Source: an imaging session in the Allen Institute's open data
# Serotonin axons in motor cortex are active while a mouse goes after water, and fall quiet once it drinks

Threaded among the neurons of this patch of motor cortex are a few thin axons from serotonin cells in the brainstem. In this session they did one thing over and over. As a water spout crept towards the mouse and the mouse began licking at it, calcium in the axons rose until they were about 50% brighter. When water came the signal collapsed, although the tongue was now moving faster than before. Near the end, the mouse sometimes let the spout arrive with little or no reaching. On those trials the rise was absent, even though the same spout brought the same water.

The session was designed to train a single cortical neuron, and that neuron learned nothing measurable. What the recording offers instead is a view of a serotonin input and the cortical cells around it, side by side, as one animal waits, reaches, drinks and loses interest.

## The circuit and the task

The dorsal raphe nucleus supplies much of the forebrain's serotonin through long, branching axons. Other work has shown that its serotonin neurons fire steadily while a mouse waits for sucrose and then burst when it arrives (Li and colleagues, 2016). Stimulating them makes mice wait longer for a reward (Miyazaki and colleagues, 2018). Those results concern the cell bodies. They leave open what message reaches motor cortex.

Here a nine-month-old, water-restricted male mouse carried a green calcium indicator, jGCaMP8s, in the axons of its raphe serotonin neurons. Its cortical neurons, presumably mostly excitatory, carried a red one, jRGECO1a. Both were imaged 19 times a second for 22 minutes in a field half a millimetre wide, 174 µm deep in layer 2/3 of primary motor cortex. The field held 297 active cortical cells, a count that probably includes some thick dendrites, and 39 stretches of axon. The axons were sampled only in part, so their percentages are approximate, and their signal is pooled unless stated otherwise. Several stretches may belong to one neuron.

Each trial began with the spout withdrawing and a tone sounding. The brightness of one chosen neuron then drove the spout back towards the mouth in nine steps. If it arrived within ten seconds, the next lick released water. The tongue could touch the spout from about the fifth or sixth step, and I call these dry contacts early licks. Licks that fell short went unrecorded. The mouse made early licks from the first trials, so it probably knew the apparatus.

From trial 41 the same brightness moved the spout more slowly, and the median wait grew from 2.4 to 5.5 seconds. The mouse was rewarded on 150 of 151 trials.

## 1. The chosen neuron's firing hardly drove the spout

That success rate is misleading. The threshold for moving the spout lay below the neuron's resting brightness, so its noisy signal was above threshold 71% of the time. The neuron produced only 28 clear calcium transients in the whole session. Of these, 54% began during the wait, which itself took up 52% of the time.

The transients did work when they came. Slow trials that contained one lasted 4.1 seconds, against 5.6 for the rest. But the neuron's trace with every clear transient removed would still have delivered the spout in about 6 seconds. Waits did not shorten over the slow trials (rank correlation with trial number, −0.07). The only hint of control was that the cell was 4 to 5% brighter during slow waits than between them, an amount that brain movement or stray light could partly explain.

Mice in this task usually raise the chosen neuron's activity within tens of trials (Daie and colleagues, 2026, a preprint). The likely reason this one did not is that water came anyway. In effect, the mouse faced a reward that approached by itself at a somewhat irregular pace.

## 2. Serotonin axons brighten by half before water

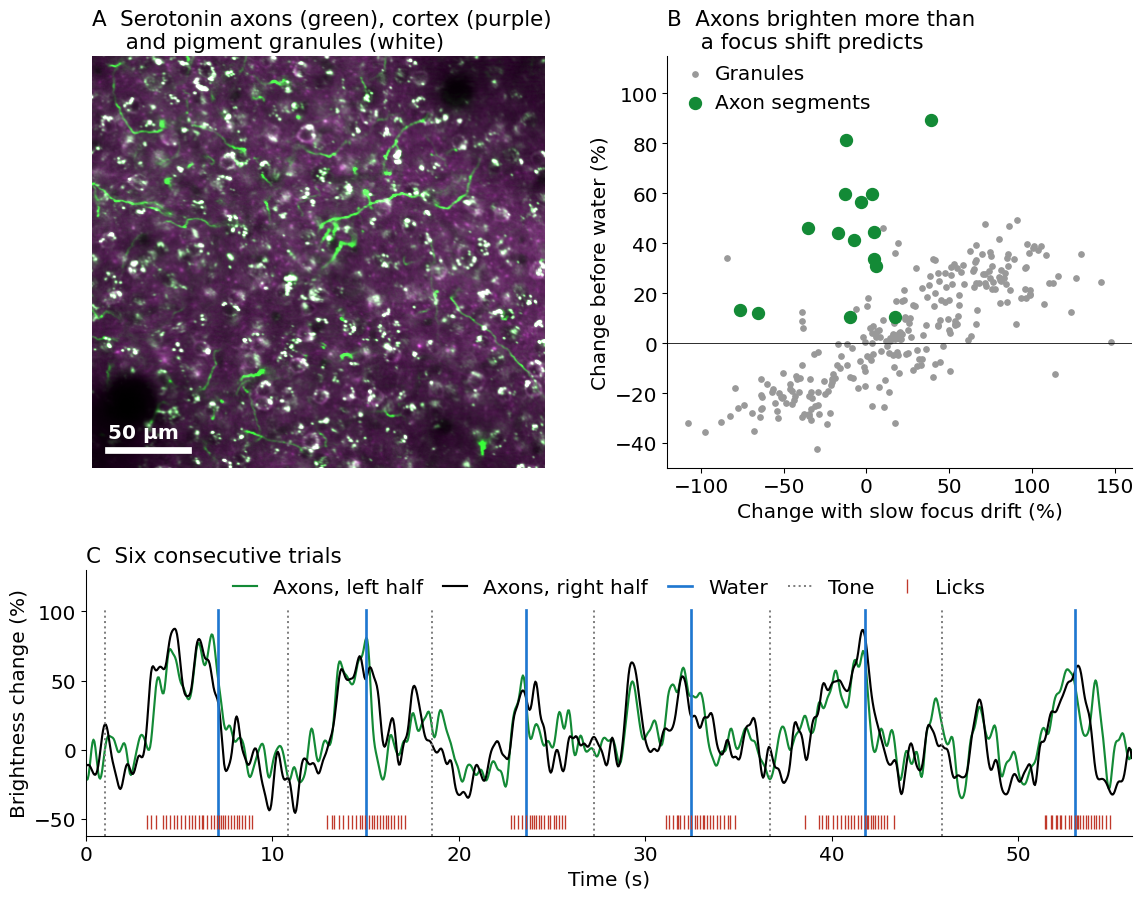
Over the first 120 trials, the axons were on average 52% brighter in the last 0.6 seconds before water than in the second before the tone. They rose on 115 of the 119 trials that could be measured. Randomly shifting the signal in time never gave more than 23%. The tone itself did nothing detectable, with a change of 2% or less in the following second.

The signal was shared across the field. Axons in the left and right halves rose by 47% and 53%, and they fluctuated together from moment to moment (correlation 0.74, panel C). All 15 stretches sampled well enough to be measured alone brightened on average, by 10 to 89% with a median of 44%. The simplest explanation is spikes arriving from the raphe, either in a few widely branching neurons or in many with a common drive.

Thin axons are easily mismeasured, and the brain did shift in depth when the mouse reached for the spout, with much the same time course. Inert pigment granules in the tissue show what such a shift does. Some brightened and some dimmed, by as much as about 40% but with a median change of only 4%, and most behaved as they did when the focus slowly drifted during the session. Most axons lay well above that relation (panel B). Allowing for depth reduced their rise only from 52% to 49%.

Stray light that varied with the trial also reached the whole image, and it is excluded from these numbers. Neighbouring tissue without visible axons changed by only a few per cent, which argues against both that light and spill-over from the red indicator.

## 3. The rise follows the approach and the reaching, more than the clock

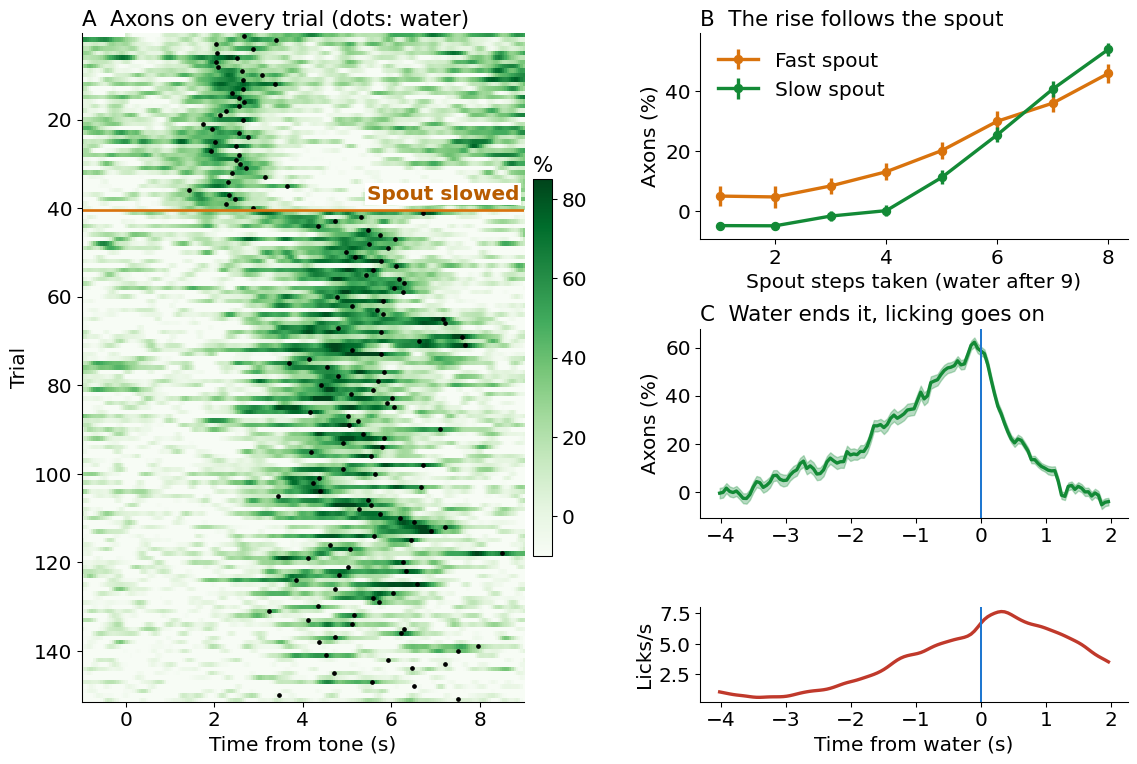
Slowing the spout separated elapsed time from nearness to water. The axons reached half their peak 1.6 seconds after the tone when the spout was fast, and 3.5 seconds after it when the spout was slow. Measured in spout steps, the two rises were roughly alike. Both climbed mainly over the second half of the journey, and they stood at 30% and 26% after the sixth step (panel B).

The change was quick but not immediate. Between 2 and 2.7 seconds after the tone, when water used to arrive, the axons had stood at 42% on fast trials. On the first slow trial they still stood at about 40%, with the spout less than halfway in. They averaged 20% over the first five slow trials and about 2% on later ones. The mouse also reached early on the first four, so it may briefly have kept to the old schedule, although so few trials give only a hint.

The mouse's own action was the best guide. On held-out trials from both speeds, time since the tone explained 34% of the variation in the axon signal during the wait. Spout position explained 46%, and licking explained 61%. Adding position to licking brought no gain. Within the slow trials alone, time and position did about equally well, and licking again did best.

The smooth ramp is partly a product of averaging. On single trials the axons often stepped up as a bout of early licks began. They started to rise about 0.4 seconds before the first contact, although the jaw and tongue were probably already moving. On long bouts they had made about a third of their rise by that contact, and they kept climbing as licking went on. A plausible mechanism is that the mouse senses the nearing spout, perhaps with its whiskers, and that the circuits which launch the reach also excite the raphe.

## 4. Water ends the signal while licking continues

If the axons simply reported tongue movement, they should be most active during drinking. They did the opposite (panel C above). On 129 trials with at least three early licks, they peaked at about 64% within roughly a tenth of a second of the valve opening. They then decayed with a time constant of 0.6 seconds, while licking sped up to 7.5 licks a second. The fall kept time with the valve, and not with the spout's arrival a moment earlier.

Two windows make the contrast plain. In the last second before water the mouse made 4.7 licks a second and the axons stood at 50%. Between one and two seconds after water it made 5.1 licks a second and they stood at 2%. Calcium and its indicator take time to clear, so the underlying firing probably dropped faster than the fluorescence did.

The activity before reward agrees with what Li and colleagues found in the raphe. The further burst they saw on receiving the reward was not evident here. Axons bound for motor cortex may come from a subset of neurons that lacks it. Alternatively, plain water may be too weak a reward, since it excited the raphe less than sucrose did in that study.

Water also changes how the mouse licks. Early licks stretch towards a distant target, whereas drinking licks meet a spout at the lips, and the brain's shift in depth subsided at the same moment. The axons could therefore be signalling the pursuit of water or the physical effort of that pursuit.

## 5. Cortical cells divide the trial into four parts, and the axons match one

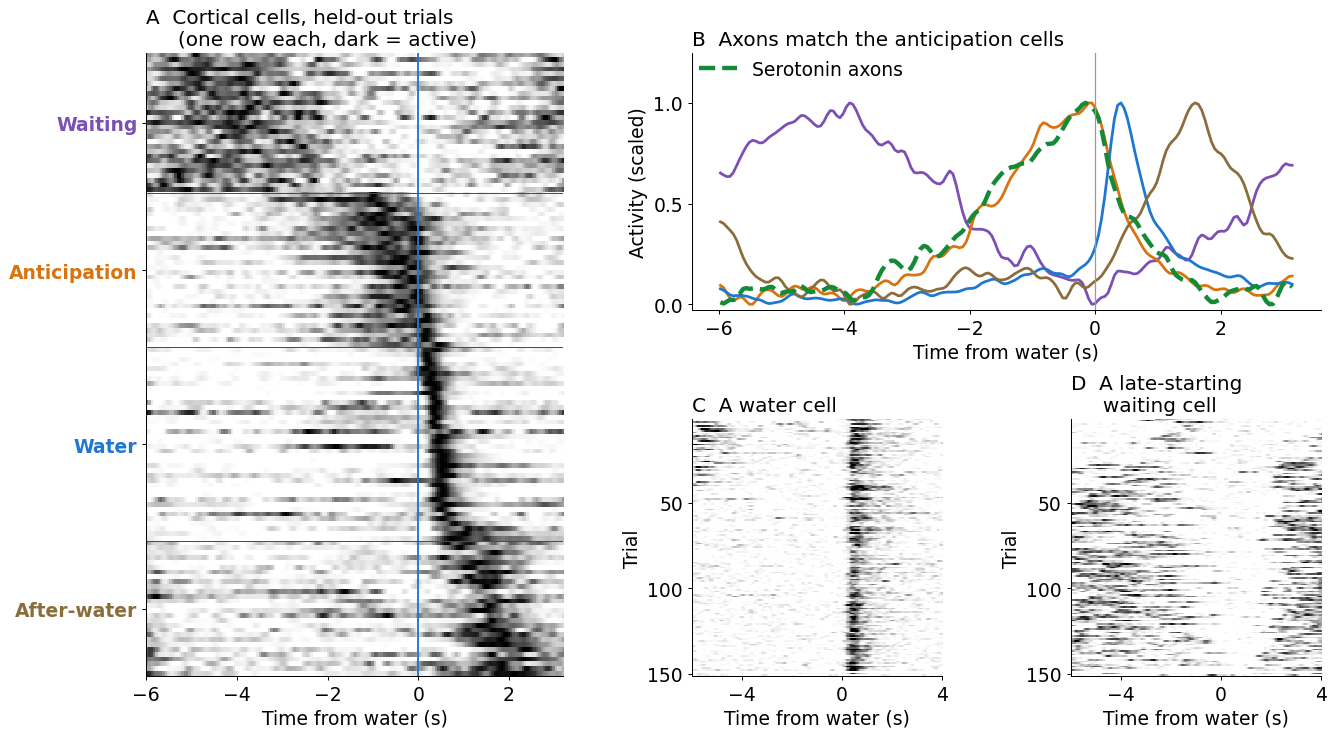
Of the 297 cortical cells, 163 (55%) were reliably more active in a particular part of the trial. Among the 122 with the clearest cell bodies the share was 70%. Brain movement can mimic such a preference, but allowing for depth barely changed the overall share, and it was still 38% when only large calcium transients counted. It is convenient to sort the cells into four groups, although their timings shade into one another.

Forty-six waiting cells were most active early in the trial, while the spout was far away, and they dimmed as licking began. Forty-one anticipation cells were active during early licking. Forty-six water cells fired briefly just after delivery, and 30 after-water cells followed a second or two later. Of cells sorted on half the trials, 91% preferred the same period in the other half. The groups were intermingled, and they changed little when the surrounding glow was subtracted more strictly. Some 20 to 30% of the waiting cells' dimming can be put down to the shift in depth, which affected the anticipation and water cells much less.

The serotonin axons ran almost exactly with the anticipation cells (panel B). The two signals correlated at 0.72, with no resolvable lead on either side. Trials with a larger axon signal also had more anticipation-cell activity (correlation 0.76), less waiting-cell activity (−0.65) and a larger water burst (0.45).

It is tempting to conclude that serotonin switches the cortex from waiting to acting, but a shared cause would give the same pattern. Once licking, brain movement and the length of the wait were taken into account, the links to waiting cells and water cells all but vanished (−0.02 and 0.05). Only the link to anticipation cells clearly survived, at 0.34, and unmeasured movements could explain that remainder. Anticipation cells were also not reliably closer to a visible axon than other cells were (27 against 34 µm). My reading is that the raphe and this cortical group receive the same drive to act, so that serotonin is probably released while these particular cells are firing.

## 6. Water cells fire as the axons fade, and they get quicker

The sharpest event in the cortex came just as the serotonin signal was ending. The water cells as a group responded on all 150 rewarded trials. The typical cell peaked a little under half a second after the valve opened, by which time the axons had lost more than half their signal. The first dry licks of a trial evoked only about a tenth as much activity in these cells, so touching the spout was not enough.

Four cells were especially dependable. Each responded clearly on 130 to 141 of the 150 rewards (one is shown in panel C above), and they lay up to 320 µm apart. Such reliability over such distances suggests a strong common input. It could carry the click of the valve, the feel of water or the command to start drinking.

Unexpectedly, the burst moved earlier by about a tenth of a second as the session went on. On trials with early licking it reached half height 0.31 seconds after the valve opened in the first 40 trials. In the following blocks the delay was 0.27, 0.25 and finally 0.21 seconds. Four fifths of the water cells shifted in that direction, and the recording clocks drifted by no more than 0.02 seconds. The cells may have come to respond to the earliest sign of delivery. A small change in tongue posture, or in how the drop formed, could do the same.

One waiting cell changed on a schedule of its own (panel D above). It was only sporadically active until about trial 30, then became active through the early part of most trials, at more than twice its former level. It began before the spout was slowed, and waiting cells as a whole showed no such growth. A gradual change in the animal's state may have carried this cell over its firing threshold.

## 7. When the mouse stops reaching, the axons stop rising

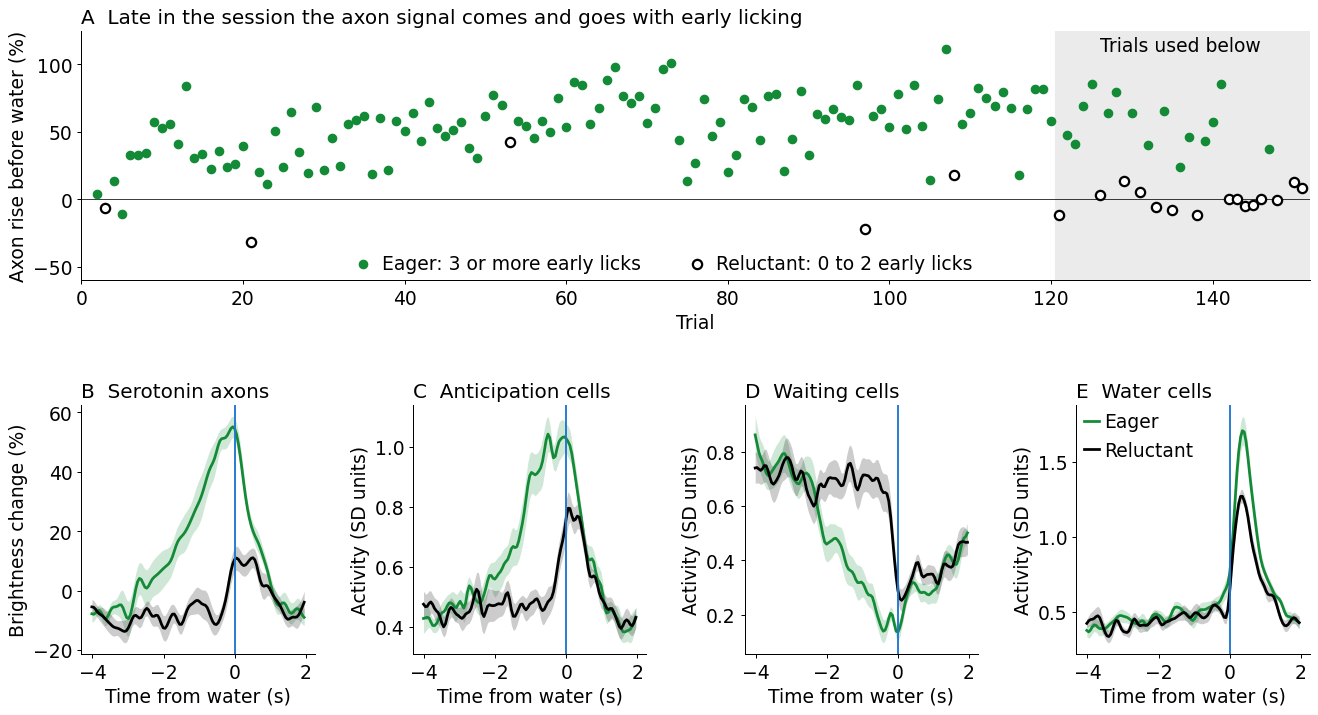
After about 120 rewards the mouse's interest flagged, presumably because it was becoming sated. Licks in the two seconds after water fell from about 13 at the start of the session to 7. The last 30 rewarded trials can be split evenly into two kinds. On 15 eager trials the mouse made three or more early licks. On 15 reluctant trials it made two or fewer, but it still collected the water.

The axons rose by 56% on the eager trials and by 0% on the reluctant ones. Only the weakest eager rise came near the reluctant ones, and the other 14 all exceeded 35%. Reluctant trials became more common towards the end, but the two kinds were interleaved, and trial 141 still produced one of the largest responses of the session. Bleaching, focus drift and exhaustion of the axons therefore cannot explain the loss. Across all slow trials, the rise tracked the number of early licks (rank correlation 0.67), and it did so equally well after allowing for the trend over time.

On reluctant trials the spout's approach predicted water as surely as ever, so the axons were not passively reporting that a reward was near. The brain also barely moved during these waits. When the mouse finally licked and drank, however, the brain shifted as far as it did during eager reaching, and the axons gave only a small response, about 14%. This could be a weak reward response that the larger signal normally hides, or a brief version of the usual signal accompanying a single reach.

The cortex changed in step. On reluctant trials, anticipation cells showed only about a sixth of their usual rise before water, and waiting cells stayed active until the mouse at last licked. Water cells still produced about 70% of their eager-trial burst. The cortical response to water thus does not require a preceding rise in these axons.

Serotonin neurons are known to shift their background firing over minutes as conditions become better or worse (Cohen and colleagues, 2015). The change here had a different form, since the rise came and went from one trial to the next. My guess is that falling thirst lowered the probability that the mouse would commit to reaching, and that the axons were recruited whenever it did.

## What this suggests

In this one mouse, the serotonin input to motor cortex marked the period in which the animal was actively trying to get water it did not yet have. It coincided with one group of cortical cells and gave way to another when the water arrived.

Serotonin is known to act on cortical neurons through both excitatory and inhibitory receptors, many of them slow. A signal with this timing could help sustain an action that has not yet paid off, which would fit the stimulation experiments on waiting. It could also influence which recently active synapses change when the outcome arrives. Both ideas are guesses, because nothing was manipulated and calcium in an axon is only a proxy for release.

The main open question is whether the axons follow wanting, effort or the arousal that comes with both. Pupil size and body movement were not available for this session, and water was never withheld after a completed approach. Recording the same axons while a mouse strains for something other than a reward, or expects water without having to reach for it, would tell these apart.

